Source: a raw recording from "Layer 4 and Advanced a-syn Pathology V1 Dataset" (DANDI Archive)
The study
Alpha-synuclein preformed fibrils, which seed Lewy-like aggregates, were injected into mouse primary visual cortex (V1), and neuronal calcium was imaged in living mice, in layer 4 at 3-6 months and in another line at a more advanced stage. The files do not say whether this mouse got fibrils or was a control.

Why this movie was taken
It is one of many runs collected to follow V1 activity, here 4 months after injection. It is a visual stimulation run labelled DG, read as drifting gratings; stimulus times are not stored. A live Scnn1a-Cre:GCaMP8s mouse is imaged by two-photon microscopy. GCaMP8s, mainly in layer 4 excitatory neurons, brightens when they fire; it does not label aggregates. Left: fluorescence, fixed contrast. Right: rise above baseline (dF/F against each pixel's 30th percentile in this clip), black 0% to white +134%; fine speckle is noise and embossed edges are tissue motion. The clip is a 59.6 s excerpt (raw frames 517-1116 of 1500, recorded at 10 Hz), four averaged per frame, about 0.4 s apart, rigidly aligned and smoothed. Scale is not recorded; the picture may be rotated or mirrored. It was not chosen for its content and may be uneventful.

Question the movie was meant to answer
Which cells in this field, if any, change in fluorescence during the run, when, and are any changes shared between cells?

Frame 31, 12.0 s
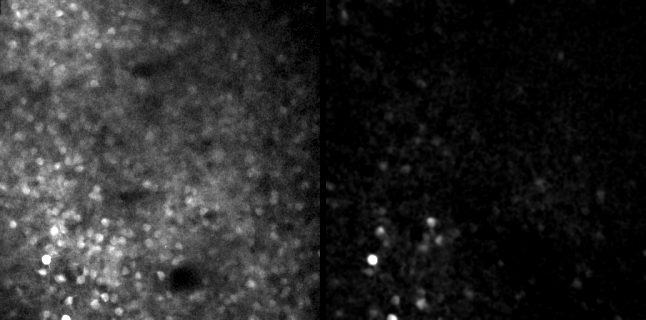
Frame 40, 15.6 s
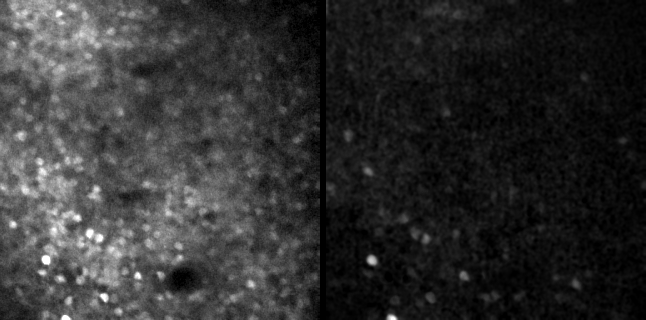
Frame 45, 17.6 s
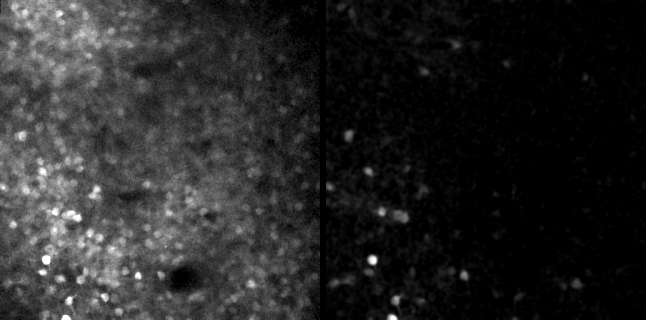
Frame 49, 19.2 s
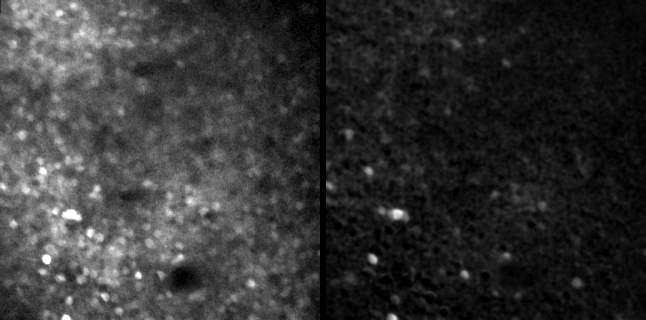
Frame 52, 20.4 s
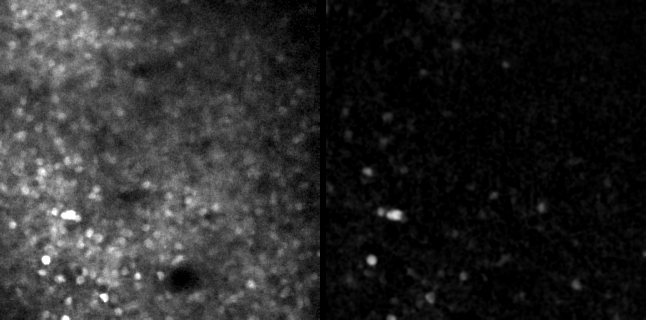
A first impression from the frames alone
The same partial group of neurons seems to be recruited again after about 10 s, with some members already paired at 11-12 s. Seen: at 45.6 s the upper-margin neuron bursts while the lower cluster neuron, the 11.2 s neuron, the soma just below the upper-margin cell, the soma at the far end of the elongated vessel and, faintly, a mid-cluster soma are also raised. By position, the same cells are strongly active between 54.4 and 59.6 s, the small one only at 59.6 s. The mid-cluster soma is also bright beside the 11.2 s neuron at 11.6-12.0 s. Inference: weak co-activation at 45.6 s may preview the late group, through recurrent ensemble reactivation or repetition of one stimulus. The notes treat these episodes separately. Caution: the weaker members at 45.6 s follow tissue movement, and the 11.2 s neuron also fires at 16 s and 28 s without the whole group.

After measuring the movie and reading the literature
Five visual-cortex neurons brighten in three shared episodes
In one minute of one recording, the same five visual-cortex nerve cells brightened around 11-12, 45-46 and 53-60 seconds, together in the first two episodes and one after another in the last, but the cells were picked after looking and neither a specific circuit nor a trigger can be shown.

The tests that matter most for a specific group came out against it or cannot be run. In the one other movie of this field, a spontaneous run, at most 3 of the 5 cells rise together, with two cells uncertainly matched. Points between cells, thresholded to the same event rate, also recur beyond shifted surrogates in all six movies, so that null does not exclude shared motion or neuropil. Alignment to grating identity and behaviour is impossible: neither is stored.

What is seen is sound for the 45 s moment. The upper cell bursts and lower, small, ceiling and mid rise by 0.24-0.43, while 200 control points never exceed 0.13. Rises are soma-shaped, and other disturbed frames do not brighten these cells. The sixth named cell has been active since 35.6 s and does not join.

The five are strong again at 52.4-59.6 s, but in sequence: lower first, small about 6 s later, never more than four rising in one frame. At 11.6-12 s the ceiling and mid cells are clear, as the first reader said; upper, small and lower lie near what control points do. Three or more of the five rise only in these three episodes.

The cells were chosen after looking. Some group of five or more recurs three times in 23% of surrogates. An unguided search does still select 11.2, 44.8 and 54.4 s as the best-matching moments, with 10 shared cells against a surrogate 95% limit of 5. Without the six named cells, 45 s and late episodes still share 10 cells against 3.9 expected (p=0.0035), but both early links are at chance (2 vs 1.2, 3 vs 2.9). The 45 s-late link is thus field-wide; the early link rests on the named cells.

Cause is untested. Other grating movies show a 4 s rhythm from which I infer the stimulus cadence; here it is faint, episodes fall at different phases, and early and 45 s trials do not match, whereas 45 s and late ones partly do. A repeated grating remains possible for that pair. "Preview" has no support beyond order.

Processing: four-frame averaging gives 0.4 s steps, so near-synchrony below that is unresolved; rigid alignment leaves focus change uncorrected; the baseline comes from this clip, the dF/F panel clips at 0 and 134%, and the excerpt ends during the late episode, with 900 of 1500 frames unseen. These could produce the faint one-frame rises but not the sustained bursts.

Nearest paper opened: PMC8376248, recurring ensembles in layer 2/3 visual cortex. What remains new is one more instance in a layer 4 line. Fibril effects (compare PMC8643497) cannot be judged.

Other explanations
1. Repeat of one grating (about 12%). Needed test, alignment to stimulus identity, cannot be run: no log. For: mean fluorescence has a 4 s rhythm in the four other DG movies (3.96-4.03 s, power 14.6-21.8), weak in the spontaneous run (3.1), so a 4 s cadence is inferred; 45 s and 52.4-52.8 s onsets are about two cycles apart. Against: here the rhythm is weak (4.07 s, power 5.5); onset phases scatter (0.89; 0.14-0.24; 0.0-0.1; 0.6-0.7); early vs 45 s trial correlation is -0.13 to 0.06; 45 s vs late is above the 90th percentile of trial pairs at most phases tried but not all.
2. Movement or focus artefact: about 5% for the strong events, 25-30% for the one-frame small and mid rises at 45.6 s and the weak early upper, small and lower rises. For: global fluorescence falls 9% at frame 115; frame correlation is low early and late; non-cell points show shared recurrence in every movie. Against: soma shape, control points, quiet cells in other moving frames, residual rigid shift at most 0.4 px.
3. Chance plus post-hoc choice (about 12% for the three-episode five-cell group). For: 23% of surrogates contain some such group. Against: the observed maximum is 7 ROIs in the same set, 0 of 500 surrogates.
4. Specific recurrent ensemble, or a preview at 45 s (about 6%). For: 5-of-5 coincidence twice. Against: as above.
5. Fibril pathology: untestable, injection status not stored.

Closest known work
PMC8376248 (opened, passages) is nearest: recurring spontaneous and evoked ensembles in awake mouse visual cortex, tested with circular-shift surrogates and frame similarity. Same: kind of phenomenon and null. Differs: layer 2/3, sessions across days, up to 46 days. Left as new: only one more instance, in a Scnn1a layer 4 line, in one minute.
PMC8643497 (opened, passages): fibril-seeded mice show more spontaneous activity and higher whisking-related pairwise correlation. Differs: somatosensory layer 2/3, striatal injection, 9 months, group comparison.
PMC11015011 (not opened, abstract): stimulus-related ensembles in awake visual cortex.
PMC5030095 (not opened, abstract): layers 2/3 and 4 of mouse V1 under locomotion; bears on the shared-state account.

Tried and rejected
Onset-rate periodicity: none significant in any movie. Common phase of the 4 s rhythm for the three episodes: not found. Transfer of pair correlations to the spontaneous run: 0.13 between matrices. Generic recurrence in 6 of 6 movies as support: withdrawn, because non-cell control points recur as well. Five-cell recurrence as exceptional by itself: withdrawn (23% of surrogates). Far cell as a member: rejected. Left-panel traces of saturated cells: rejected.

